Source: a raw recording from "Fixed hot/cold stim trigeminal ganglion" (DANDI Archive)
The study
Larval zebrafish are imaged by two-photon microscopy while flowing water is warmed and cooled in a fixed sequence, to ask how trigeminal ganglion neurons (somatosensory neurons of the head) respond to hot and cold. The study description also names the lateral hypothalamus.

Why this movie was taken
It is one of several planes from fish 59 (6 days post fertilisation, nac -/-; Elavl3-H2B:GCaMP6s), each with its own run; it was not chosen for its content and may be uneventful. Single panel, plane index 5, aimed at the trigeminal ganglion; neighbouring brain and ganglia may be included, and no structure is labelled. Nuclear GCaMP6s brightens as calcium rises in neurons. The file name says "vglut", possibly an unlisted second label. 0-1073 s, 198 frames, 5.4 s averaged per frame, so brief events are blurred; 0.434 µm pixels, light smoothing, fixed contrast, no motion or bleaching correction. Sideways or depth shifts can mimic activity. Water: about 24 °C at start, 20.5 at 90 s, 23.5 at 119 s, 27.7 at 183 s, 30.1 at 230 s, 29.8 at 314 s, 20.5 at 436 s, 19.5 at 510 s, 23.5 at 560 s, 24.4 at 636 s, 28.8 at 678 s, 29.5 at 747 s, 25.2 at 823 s, 24.2 at 878 s, 19.5 at 981 s, 26.2 at 1036 s, 26.5 at 1073 s.

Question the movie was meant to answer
Does fluorescence in any nuclei change with water warming or cooling, where and when, and can such changes be told apart from tissue movement?

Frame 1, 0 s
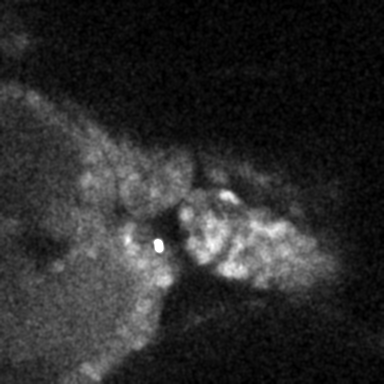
The compact lobed cluster beside the brain is probably the trigeminal ganglion, where the cell bodies of the head's somatosensory neurons are packed together. A thin dark cleft divides it, so part may belong to a neighbouring cranial ganglion. A dark gap separates it from the larger, dimmer tissue, which is probably brain with a rim of densely packed neuronal nuclei around paler interior, perhaps neuropil.

In other work, trigeminal neurons end as free nerve endings in the head skin, where heat- or cold-sensitive channels (TRP channels among them) depolarise them. Spikes then travel into the hindbrain, and calcium entering the soma reaches the nucleus, where H2B-GCaMP6s reports it slowly and smoothly. The warming and cooling sequence asks which neurons follow heat, cold or the rate of change.

At about 24 °C the ganglion nuclei already differ in brightness, with a few bright ones at the cluster's edges and many merging together. One frame cannot separate resting calcium from sensor expression or depth, so this is a baseline rather than evidence of firing. The saturated compact body at the brain's edge could be a strongly expressing or unhealthy cell, or the possible second label; it cannot report further rises, but it is a good landmark for movement.

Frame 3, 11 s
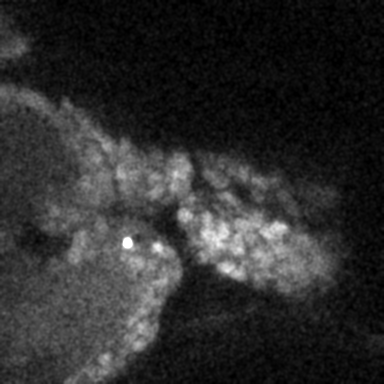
The fish's head is probably shifting or settling in depth, so the imaging plane now cuts through different cells; the neurons are not clearly responding to temperature. The water should still be close to 24 °C, only starting its slow cooling. Changes appear together across unrelated tissues: the brain margin bulges further toward the ganglion, the ganglion's internal cleft becomes indistinct, and a strand of dimmer cells along its outer side comes into view. The round nucleus at the ganglion's brain-facing tip stays almost in place, which argues against a large sideways slide.

The bright cell on the ganglion's outer edge fades over about 11 s. Nuclear GCaMP6s could decay over such a time, but here loss of focus explains it as well.

The saturated body at the brain edge was not a lasting landmark: a second appears deeper in the brain by 5 s, then the first dims. These are probably separate bodies at different depths, making them better indicators of depth shift than of calcium.

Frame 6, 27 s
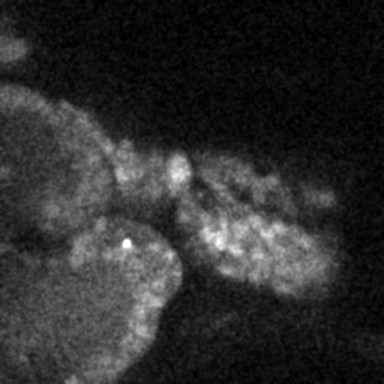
The head is probably still sinking or rising slowly through the imaging plane, so neurons keep entering and leaving focus, and no temperature response can be isolated yet. The water has probably begun to cool only slightly. The round nucleus at the ganglion's brain-facing tip fades steadily, as do the bright cells on its inner edge and a bright nucleus in the nearby brain lobe. Meanwhile the saturated body shrinks without moving sideways, as a compact object leaving focus would. Gaps open between the main ganglion and its outer strand, and a small cell group emerges beyond the strand's far end. Calcium cannot create these anatomical changes.

The compact cell group bridging brain and ganglion becomes brighter and more sharply bounded, mostly by 16-22 s. These cells could be cooling-activated, but the changing outline makes arrival in focus more likely. A calcium response would be more convincing if they brightened again at the later cooling with stable neighbours.

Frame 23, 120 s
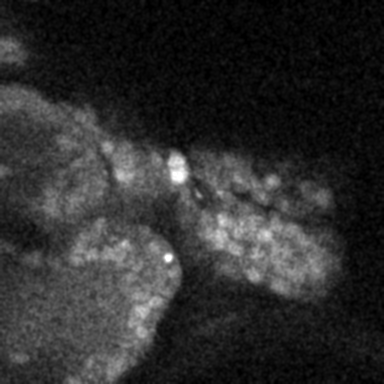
The head drifts only slightly during most of the cooling, then shifts in depth over about 20 s as the water rewarms, from 103 s onward. This corrects the earlier suggestion of continuing slow drift. The deeper saturated body fades while another appears near the brain edge. This one lies about 7 µm from the body seen at the start, so it is probably a third body and the plane has reached a new depth. A swim attempt could do this, as could thermal or flow disturbance of the mount, though the gradual course favours the mount or tissue.

Within the steadier stretch, one neuron far along the brain rim flares alone at 65 s, with water near 22 °C and falling. It fades over the next two frames, losing about two thirds of its excess each time, while its neighbours and the plane stay unchanged. That pace suits a brief calcium burst, but one event cannot tie it to cooling.

The ganglion shows no widespread cold response as water falls toward 20.5 °C. The nuclei on its brain-facing margin brighten around 87 s, but they do so together with the deeper body and as the bridging pair dims, so refocusing explains them. The bridging pair then brightens at 120 s with the depth shift, which prevents attributing it to warming.

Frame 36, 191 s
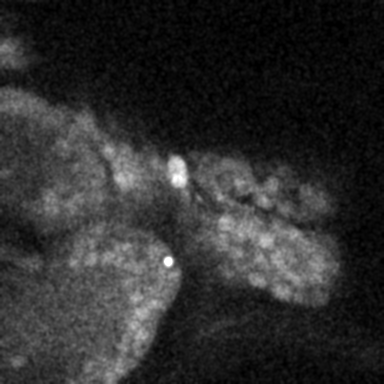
A few neurons at the ganglion end farthest from the brain begin to respond as the water warms past about 26 °C. They lift weakly at 163 s and flare together at 174 s, near 27 °C: a pair of touching nuclei and a patch of neighbours closer to the tip. All are almost back to baseline at 180 s. The rest of the ganglion and the brain hold their positions and brightness through the flare, so this is probably a brief, synchronous calcium burst in heat-sensitive cells. One flare cannot yet exclude another trigger, such as a swim attempt.

The ganglion shows no widespread heat response. The bright mid-ganglion nucleus can be followed throughout without a clear rise, and the bridging pair stays bright without climbing with temperature, so strong expression, high resting calcium or a favourable depth explains them better.

The nuclei on the ganglion's brain-facing margin gradually fade, most clearly after about 153 s. Warming could quiet cold-sensitive neurons, but the opposite end of the ganglion becomes more sharply bounded and ganglion and brain shift slightly in the same direction, so slow drift or tilt of the head probably explains the fading.

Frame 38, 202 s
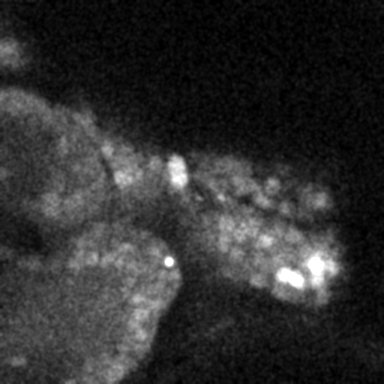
A small group of neurons at the ganglion end farthest from the brain has probably fired strongly and together, flooding its nuclei with calcium. Their nuclei are unremarkable at 196 s but saturated by 202 s: a pair that looks like two touching nuclei, and a second bright patch with dimmer neighbours. They are the cells that flared more weakly at 174 s, so the response is repeating in the first warm period. Water is near 27.5 °C, level for the moment after its first rise, so heat-sensitive trigeminal neurons firing in bursts once warm enough is a good explanation, and the response is sparse.

Depth change is a much weaker explanation. The bridging nuclei, the body at the brain edge, the mid-ganglion nucleus and the nuclei around the flare keep their places to within about 0.2 µm and nearly their brightness, so no tissue shift accompanies the event. A very brief twitch blurred within the 5.4 s frame cannot be excluded entirely, but it would have to spare every other cell. Touch or strain from a swim attempt could also have fired these neurons; another burst in the second warming would favour heat.

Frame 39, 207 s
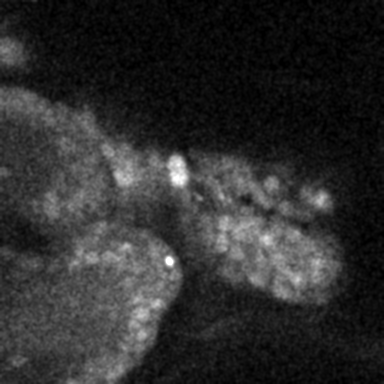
The far-end neurons have shed nearly all of their calcium signal within one 5.4 s frame, so the firing at 202 s was a short burst. Only a modestly bright nucleus remains near one end of the former pair, with perhaps a fifth of its earlier excess, as expected of calcium still clearing there. The fall is fast for a nuclear indicator, though not impossible: nuclear GCaMP3 in zebrafish neurons halved in about 2 s [PMC4244806]. A brief movement would be the alternative, but the ganglion, bridging pair and brain keep the same positions and texture before, during and after the flare, so nothing shows a tilt and return.

A second change follows at once. The nucleus at the outer strand's far end, dim and diffuse until 196 s, brightens at 202-207 s in place, with its neighbours little changed. It may be a second neuron responding in the warmth, near 27.7 °C, with a slower course than the far-end group, although a local change of focus is harder to exclude for a single cell at the edge. No ganglion-wide heat response is evident.

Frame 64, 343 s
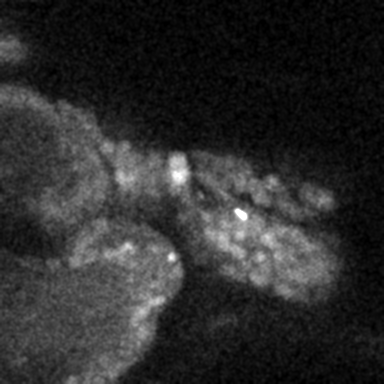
The same far-end neurons fire again in episodes while the water is held near 30 °C, strengthening the case for heat-sensitive cells that burst instead of staying active. They flare strongly at 251 s and 300-305 s, with smaller rises at 272, 289 and about 327 s, and are near baseline between. At the two strong flares the rest of the tissue keeps its place and depth. The head does drift slowly in depth from about 261 s, but gradually, and cannot make these one- to two-frame events.

The nucleus at the outer strand's far end stays bright to 234 s, dims by 240 s and returns only partly, so it does not follow sustained heat. The brain-facing nuclei become distinct again by 272 s with the depth drift while the water is still hot, which weakens the cold-sensitive reading.

At 338-343 s, as the water starts to cool, an elongated body about 7 by 3 µm lights up within one frame at the main lobe's cleft-facing edge. Nothing around it moves at that moment, so it is either a small neuron firing or a bright cell or debris arriving there.

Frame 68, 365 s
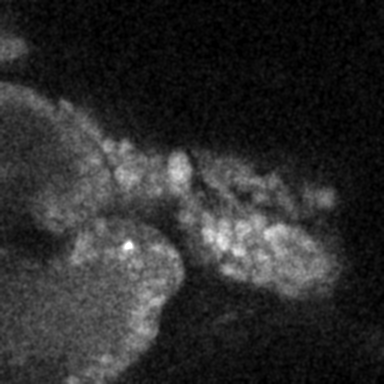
The neurons along the ganglion's brain-facing margin become brighter and more distinct as the water cools from near 30 °C, but mostly because the head is changing depth. The body at the brain edge fades, the deeper one brightens and the bridging pair dims in step with them. The deeper body nears saturation, so it hides continuing movement; the pair is still dimming at 365 s, which shows the plane has not settled. The margin nuclei therefore give no separable cold response.

This swap reverses the one at 103-120 s, so the plane has probably returned near its depth during the first cooling. Temperature itself may be shifting the mount or tissue; if so, movement would repeat with every cooling, and recurrence alone would not prove cold sensitivity.

The elongated body at the cleft-facing edge shrinks by 349 s and is nearly gone by 354 s. It appeared when nothing else moved and fades over about two frames, as a brief calcium rise would, but its fading overlaps the depth shift, so loss of focus may have shortened it.

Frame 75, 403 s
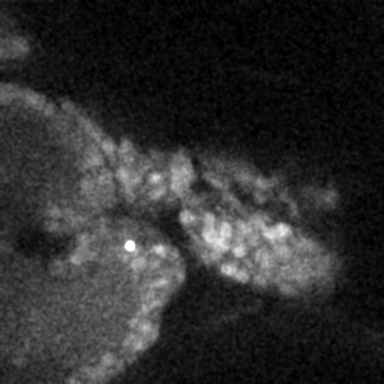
The head is probably still drifting slowly through the imaging plane as the water cools through the mid-20s, and this explains most of the brightening along the ganglion's brain-facing margin. The deeper saturated body widens steadily until about 381-392 s. Over the same period the round nucleus at the ganglion's brain-facing tip sharpens from a faint patch, and a nucleus farther along that margin brightens. Meanwhile the ganglion's far end blurs and the bright bridging pair dims, so the tissue is probably tilting as well as changing depth.

The tip nucleus was also visible near the start, then faded as cooling had barely begun. Its return therefore fits a restored plane better than cold activation.

By 392-403 s the deeper body is nearly stable and the margin nuclei stay bright without clearly climbing. A small nucleus beside the bridging pair stands out at 403 s, near 23.5 °C, while its neighbours keep their places and brightness. That is how a brief calcium rise in a cooling-sensitive neuron would look, though one frame cannot establish it. No ganglion-wide cooling response is evident.

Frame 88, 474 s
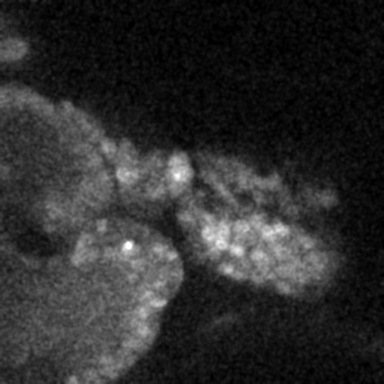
The neurons show no sustained cold response as the water reaches its coldest stretch, near 20 °C. Ganglion nuclei change little until about 436-452 s. The head then probably drifts slowly back along its earlier path: the deeper saturated body shrinks, the tip nucleus and the bright nucleus on the brain-facing margin fade, the ganglion's far end becomes more distinct, and a bridging nucleus brightens by 463-474 s. This reverses the depth change and tilt seen during the preceding cooling.

The fading margin nuclei further weaken the cold-sensitive reading, because they dim while the water stays cold. Cold-sensitive neurons that respond mainly to falling temperature could adapt like this, but the accompanying drift is the simpler explanation. The bridging nucleus was also bright in warm water, so its return probably reflects depth rather than cold.

The neighbour of the bridging pair that stood out at 403 s is indistinct by 414 s. A brief calcium rise is possible, but it did not persist with cooling.

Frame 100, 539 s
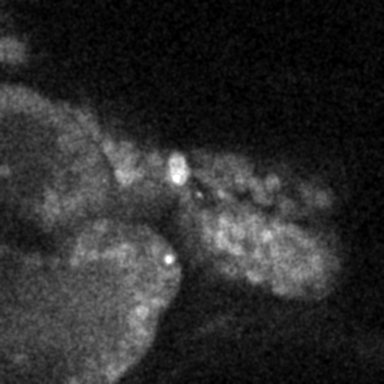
The neurons show no sustained response at the coldest point, about 19.5 °C: the main lobe's nuclei keep much the same pattern until about 528 s. As the water rewarms to roughly 22 °C, the head probably shifts in depth. The deeper saturated body weakens and is gone by 539 s, while the one at the brain edge, faintly visible beside it from about 496 s, becomes bright. Seeing both together supports two separate bodies at different depths.

The same swap accompanied the first rewarming at 103-120 s, so movement now looks linked to the temperature cycle, probably through thermal or flow effects on the mount or tissue, though a temperature-triggered swim attempt remains possible.

The bridging pair sharpens and brightens at 539 s, again as at 120 s. Repetition alone would suggest warming-activated neurons, but the same depth change repeats too. The brain-facing margin nuclei fade in that step, as focus loss predicts, so their dimming is not good evidence of cold-sensitive cells falling silent.

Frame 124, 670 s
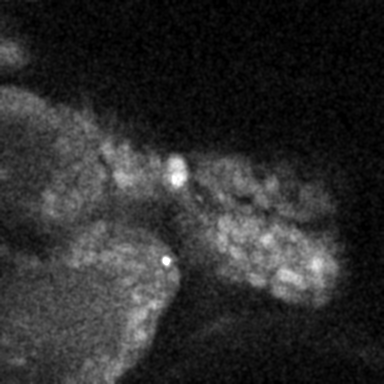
A few neurons at the ganglion's far end, away from the brain, fire again as the second warming passes about 26 °C, making them the movie's best candidates for heat-sensitive cells. From 561 to 648 s, with water near 24 °C, they stay quiet although the plane sits at much the same depth as in the first warm period. The tip patch lifts at 654 s, near 26 °C, and by 670 s, at about 28 °C, the touching pair and the patch stand out together. They are the group that flared at 174 and 202 s, at similar temperatures in the first warming, so the repeat predicted then has occurred. Heat-gated channels in their skin endings could drive this firing. Zebrafish are reared at 28.5 °C [PMC12633415], so this would signal harmless warmth, not noxious heat.

Depth does not explain the timing. The mid-ganglion nucleus, bridging pair and brain-edge body stay bright, and the head drifts sideways only slowly. The nuclei beyond the outer strand fade gradually from about 630 s, before and independently of the flare. Swim attempts provoked by warmth could still help trigger the bursts.

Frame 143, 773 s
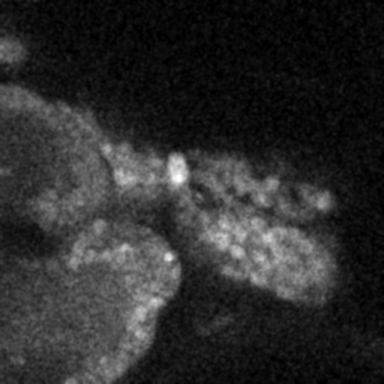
The far-end neurons fire in a cluster of bursts as the water approaches 29 °C, then fall nearly silent in sustained warmth. The pair and tip patch stay partly raised at 675-686 s, with another rise at 681 s, and flare most strongly at 692 s, nearly to saturation. They are close to baseline by 703 s, and flare once more at 757 s, with water near 29 °C. Most bursts gather around the end of the temperature rise, so these cells may respond best to warming and adapt when heat is held, while still bursting occasionally.

Movement does not account for this. At 692 and 757 s the neighbouring nuclei, bridging pair and brain keep their places, and the depth drift that dims the brain-edge body from about 720 s is far slower than the flares.

The nucleus at the outer strand's far end has a different course: faint at 670 s, rising from 703 s to a peak near 719 s, then moderately bright from 741 to 773 s without a dip at 757 s. It brightened after the first bursts of the earlier warm period too, so it may be a slower warmth-responsive neuron, with local focus as the alternative. No ganglion-wide heat response appears.

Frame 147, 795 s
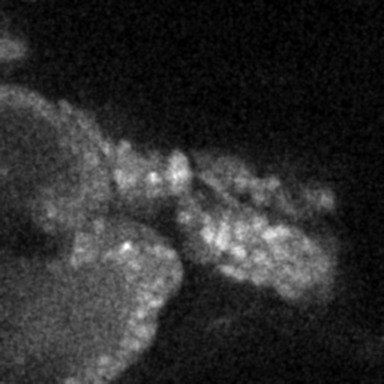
The head is probably drifting in depth again as the water cools from roughly 28 to 27 °C, carrying the same neurons back into focus as in the first cooling. The swap is gradual: the brain-edge body fades from 779 s and is indistinct by 795 s, while the deeper one grows compact and bright. The bright bridging cells dim together. Interpolated water temperature at this swap is close to that at 349-354 s, which strengthens the idea that cooling moves the mount or tissue.

Several nuclei near the ganglion's brain-facing end and along its cleft-facing side brighten over the same 22 s, and the tip nucleus re-emerges at 795 s. Cold-sensitive neurons could rise this slowly, but refocusing predicts the same change.

A small nucleus beside the bridging pair climbs steadily from 779 s, probably the neighbour seen at 403 s. Its recurrence makes it a tentative cooling candidate, though it too reappears with this depth shift.

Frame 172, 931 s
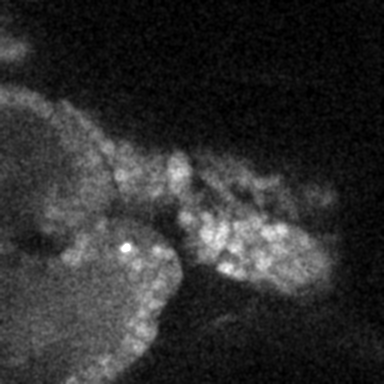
Two nuclei are the best candidates for neurons excited by falling temperature. The small nucleus beside the bridging pair peaks at 807-812 s, as the water cools through about 26 °C, then drops to a dim remnant by 823 s. It does not return at 888 s although the deeper body and ganglion outline then look much as they did at 795 s, and it rises well above what the depth change predicts. A nucleus in the outer strand flares from 807 s, peaks at 812-817 s and is back to baseline by 828 s, while its surroundings barely change. Its fast rise and its fall over two frames fit a calcium burst better than a focus crossing. One cooling is not enough to prove that either follows temperature.

The brain-facing margin nuclei instead follow depth. The tip nucleus sharpens by 839 s, fades through 888-910 s with water near 24 °C and returns by 931 s, in step with the deeper body and opposite to the bridging pair. The lower margin nucleus brightens in the same proportion, so no added cold response is needed. The brain-rim neuron that flared at 65 s steps up again at 883-905 s.

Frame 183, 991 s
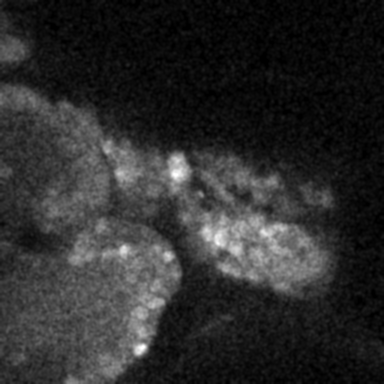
One neuron far along the brain rim has probably fired strongly near the coldest point. It is the nucleus that flared at 65 s and brightened modestly at 883-905 s. It lifts at 965 s, saturates at 970 s with water near 20 °C, then fades in place through 991 s. The rim nuclei beside it and the plane stay steady at its onset, so a calcium burst is more likely than a bright cell crossing the plane. All three episodes came in falling or cold water, but the cell stayed quiet through the long cold stretch around 480-535 s at a similar depth, so it is not a simple cold detector.

The head is meanwhile drifting back through the plane while the water is still cooling toward 19.5 °C, much as in the first cold stretch. The deeper saturated body shrinks from about 953 s, a spot at the nearby brain edge sharpens by 980-991 s and the bridging pair brightens. The tip nucleus fades by 970 s and the lower margin nucleus by 991 s, with the depth and before rewarming.

The small neighbour of the bridging pair does not clearly flare during this renewed cooling, so its cold-sensitive reading weakens.

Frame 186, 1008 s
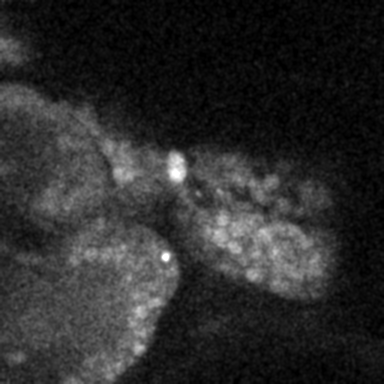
The head is probably moving through the imaging plane again as the water rewarms from near 20 to roughly 23 °C, so the ganglion shows no separable warming response. The deeper saturated body fades by 997 s and is lost by 1002 s, while the brain-edge body brightens step by step into a sharp, saturated point. This is the third rewarming with this swap, and at similar interpolated temperatures, which strengthens the link between water temperature and depth.

The neurons behave as that movement predicts: the bridging pair brightens as before, the nuclei along the ganglion's brain-facing margin lose contrast, and another nucleus on its lower edge becomes distinct only at 1008 s. The far-end neurons stay quiet, as they did in the earlier rewarmings below about 25 °C.

The neuron farther along the brain rim rebrightens at 997-1002 s, then keeps about a third of its excess at 1008 s. That matches the pace of its decline after the 65 s flare and suits clearing nuclear calcium, so a second burst is likely. The accompanying depth change may have exaggerated the fall.

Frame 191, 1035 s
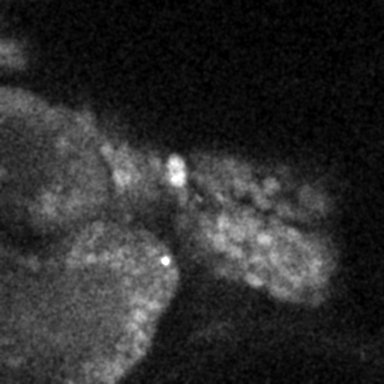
The ganglion shows no separable warming response as the water rewarms from about 23 to 26 °C. One nucleus near the middle of the main lobe emerges gradually, barely separable from its neighbours at 1008 s and standing out by 1029-1035 s. That only returns it to the brightness it usually holds, at several temperatures, after a low point during the depth swap; it dipped in the same way after the swap near 540 s. Refocusing explains it better than warmth.

The far-end neurons stay quiet in this interval, although the plane is at the depth where they flared before. The water has only just reached 26 °C, about where they first stirred in the two earlier warmings, so their silence is consistent with a threshold near there.

A small residual tilt remains visible. Brain and ganglion shift slightly together by 1035 s, the curved row of nuclei in the far half of the lobe loses definition after 1008 s, and the nuclei nearest the brain soften at the end. The rim neuron begins to brighten again at about 1035 s.

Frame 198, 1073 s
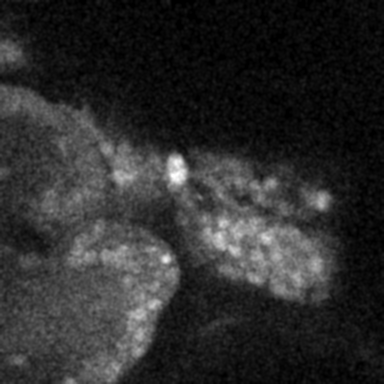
Several nuclei brighten separately in the last 40 s, but they do not share one relation to temperature, which dips from about 26 to 25 °C by 1062 s and then climbs to 26.5 °C. The far-end tip patch flares alone for one frame at 1051 s, near 25.6 °C, and lifts again at the end: probably the same heat-responsive group near its threshold. The rim neuron that fired at 970-1002 s rises from 1041 s, peaks at 1051-1057 s and fades in place, so it is not exclusively active in the cold. The nucleus at the outer strand's far end is faint through 1046 s, gains brightness from 1057 s and is still climbing at the end. It also brightened in both warm periods, but it vanished in hot water too, so it does not simply track temperature. Slight refocusing remains possible for it, as the brain-edge body weakens and the brain-facing nuclei sharpen.

Across the run, no ganglion-wide thermal response appears. The slow changes in most nuclei follow depth, which itself follows water temperature. The brief far-end bursts do not: they occur in steady tissue and recur in both warm periods, so a small heat-responsive group is the best reading.

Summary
Trigeminal neurons sense head-skin temperature through free nerve endings. In other work, thermally gated channels there trigger spikes that raise calcium in the soma, which nuclear GCaMP6s reports. Here the probable ganglion, beside the brain, kept most of its nuclei at similar brightness through warming, cooling and rewarming.

A small group at the ganglion's far end was the exception. It flared together at 174, 202, 251, 300, 670-692 and 757 s, with weaker rises between, and one patch flared at 1051 s. Every flare came in water above about 25.5 °C. Other tissue did not shift during these flares.

The largest slow changes were movement in depth. Saturated bodies in the brain swapped: toward the brain-edge body during rewarming (103-125, about 528-539 and 997-1002 s), and toward the deeper one during cooling from heat (349-354 and 779-795 s). The bridging pair brightened and the brain-facing nuclei faded with the first state, and the reverse with the second.

A nucleus beside the bridging pair (403, 795-817 s) and one in the outer strand (807-823 s) brightened during cooling from heat. One brain-rim neuron flared at 65, 970-1002 and 1046-1057 s.

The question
Yes, for a few nuclei. The far-end group responds in warm water, beginning near 26 °C in both warmings, and its bursts can be told apart from movement: they lie in the same places each time, the surrounding nuclei stay within about 0.2 µm, and the group is silent at 545-648 s at the same depth in 24 °C water. A separate run of the neighbouring plane in this fish shows flares at the same end and in the same two warm periods. Their fast decay does not rule out calcium: nuclear GCaMP3 halved in about 2 s in zebrafish neurons [PMC4244806]. Two warm periods cannot separate direct heat sensing from warmth-triggered swimming. The cooling candidates (403, 795-817 s) are weaker: they exceed what depth predicts, but did not recur in the last cooling. Brain-facing and bridging nuclei follow depth, as 474 and 1073 s show, so a weak response in them cannot be excluded.

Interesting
1. The far-end neurons burst episodically, most densely while warming ends, and thin out in held heat. They may encode warming with adaptation, in a harmless range, since zebrafish are reared at 28.5 °C [PMC12633415]. Confidence that they are neural is fairly high, that they sense heat directly moderate. Slow and fast ramps to the same temperature in paralysed fish would test it.

2. The nuclei brightening in cooling lie in the outer strand and beside the bridging pair, apart from the far-end group. In another plane of this fish many outer-strand nuclei fire, mostly in cooling or cold, so warm and cold cells may be spatially segregated. Confidence is low to moderate. Volumetric imaging with repeated steps in both directions would map them.

3. The depth swap occurs near 27-28 °C on cooling but about 21-23 °C on rewarming, and the plane drifts back during sustained cold. Depth follows the rate of temperature change, about 30 s late, better than temperature itself, and the same drift recurs in the neighbouring plane's run. Thermal expansion of the mount or objective is therefore more likely than behaviour. Beads in the agarose, and flow changes at constant temperature, would distinguish these.

